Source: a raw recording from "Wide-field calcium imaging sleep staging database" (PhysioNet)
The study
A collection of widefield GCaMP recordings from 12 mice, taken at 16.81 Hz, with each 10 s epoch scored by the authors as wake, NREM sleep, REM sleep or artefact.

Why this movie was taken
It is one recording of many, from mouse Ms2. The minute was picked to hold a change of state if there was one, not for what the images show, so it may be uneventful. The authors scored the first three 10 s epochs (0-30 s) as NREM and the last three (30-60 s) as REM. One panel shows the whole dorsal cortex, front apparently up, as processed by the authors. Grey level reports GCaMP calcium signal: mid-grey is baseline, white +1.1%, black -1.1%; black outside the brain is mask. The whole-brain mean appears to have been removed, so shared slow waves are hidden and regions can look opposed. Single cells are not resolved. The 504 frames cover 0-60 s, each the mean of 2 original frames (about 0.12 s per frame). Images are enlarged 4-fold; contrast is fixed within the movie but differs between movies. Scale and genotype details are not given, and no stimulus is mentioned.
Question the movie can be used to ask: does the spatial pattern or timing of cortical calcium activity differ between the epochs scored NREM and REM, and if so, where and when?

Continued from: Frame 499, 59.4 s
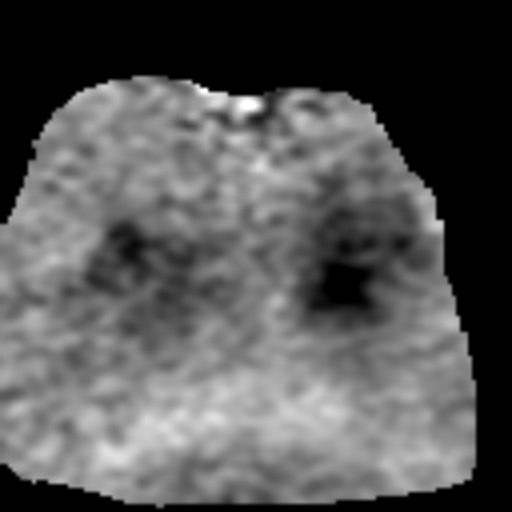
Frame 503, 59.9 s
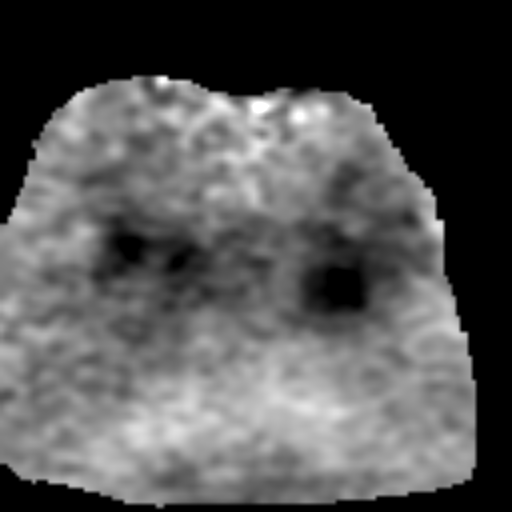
Sensorimotor cortex ends the recording in the same relatively quiet state, and the low on the weaker side has become deeper. Somatosensory populations there fell further at 59.5 s and again by 59.8 s. They still form two medial foci at 59.9 s, opposite the persistent compact low in the dominant hemisphere. Parietal-visual cortex, with some probable retrosplenial territory, stays moderately high throughout. Reduced sensorimotor drive on both sides during REM is a plausible cause, but mean removal exaggerates the contrast.

Both lows weakened together at 59.6 s and were deep again about 0.1 s later. GCaMP normally decays more slowly than that, so this was probably not a burst of firing but movement, pulse-related blood signal or a processing effect. Similar one-frame reversals occurred at 14.1, 27.1 and 32.4 s, in epochs scored NREM as well as REM, so they do not mark the sleep state; the lasting sensorimotor low does not depend on them.

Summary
GCaMP reports the summed calcium of many cortical neurons, here relative to the brain-wide mean. During the first 21 s of scored NREM, medial somatosensory and adjoining motor populations were repeatedly raised, at about 3.0 to 6.8 (two peaks), 8.2 to 9.9, 10.4 to 11.1, 12.4 to 14.9 and 17.3 to 21.0 s. They were usually stronger in one hemisphere, and parietal-visual areas often dipped. Recurrent excitation probably ignites such local up states, and adaptation and inhibition probably end them. Frontal cortex often peaked 0.5 to 1 s earlier (2.4, 7.4, 11.8, 16.5 s) but not always. One-frame reversals, as at 14.1 and 27.1 s, are too fast for GCaMP and were probably movement, blood signal or processing.

From 21.2 s the balance reversed in episodes, with sensorimotor cortex low beneath active posterior cortex at 24.5 to 25.1 and 26.1 to 27.4 s. After 30 s, a weak sensorimotor excess returned at 31.0 to 32.3 s, then visual cortex on the dominant side was raised for much of 34.8 to 38.0 s. Sensorimotor lows then shifted and deepened but rarely cleared. REM neuromodulation is a plausible cause, but mean removal, movement and blood signal could contribute.

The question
Partly. The spatial pattern differs. Sensorimotor minus posterior signal averaged +0.56, +0.35, -0.23, -0.36, -0.44 and -0.62% in the six 10 s epochs, so the sign changed around 21 s, within scored NREM, and the contrast then grew. A probable retrosplenial excess was clear only after about 51 s.

Timing also differs. Raised states began every 2 to 3 s until 12.4 s and the last started at 17.3 s. After 33 s sensorimotor cortex never rose above the mean for more than a frame, although it still fluctuated at about 60% of the earlier amplitude.

This does not show that REM caused the difference. Two other recordings scored NREM then REM, one from this mouse, also had deeper sensorimotor lows with posterior excess early in REM, but another minute from this mouse, scored mostly awake, went from +0.31 to about -0.4% without any REM. Mean removal hides shared slow waves, and the images do not identify sleep state independently.

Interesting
1. Sensorimotor cortex reversed about 9 s before the scored boundary. In other mice the occipital-high, sensorimotor-low pattern becomes commoner over the 20 s before REM [PMC9653484], so this may be a normal approach to REM; NREM also visits the pattern, and slow drift is possible. Confidence in the timing is high, in a REM cause low to moderate. Align many transitions to simultaneous EEG and EMG, keeping the global signal.

2. The hemisphere with stronger NREM bursts later held the deepest compact low, in overlapping medial territory (44.1, 59.4, 59.9 s). Its swings were about 1.5 times those of the other side, in close step with it, and larger in two of three other recordings of this mouse. This favours a difference in gain, from expression or window quality, over unusual circuits there. Confidence in the asymmetry is high, in a neural cause low. Compare with reflectance imaging, a calcium-insensitive fluorophore and local electrodes.

3. Posterior dips sometimes preceded sensorimotor bursts (8.1, 12.2, 17.2 s), but across the first 21 s the two were most opposed at zero lag, with no consistent posterior lead. Mean removal favours such opposition, so parietal-visual quiet permitting sensorimotor ignition has little support here. Confidence is low. Test with lag analysis without mean removal, then brief optogenetic silencing of parietal cortex.

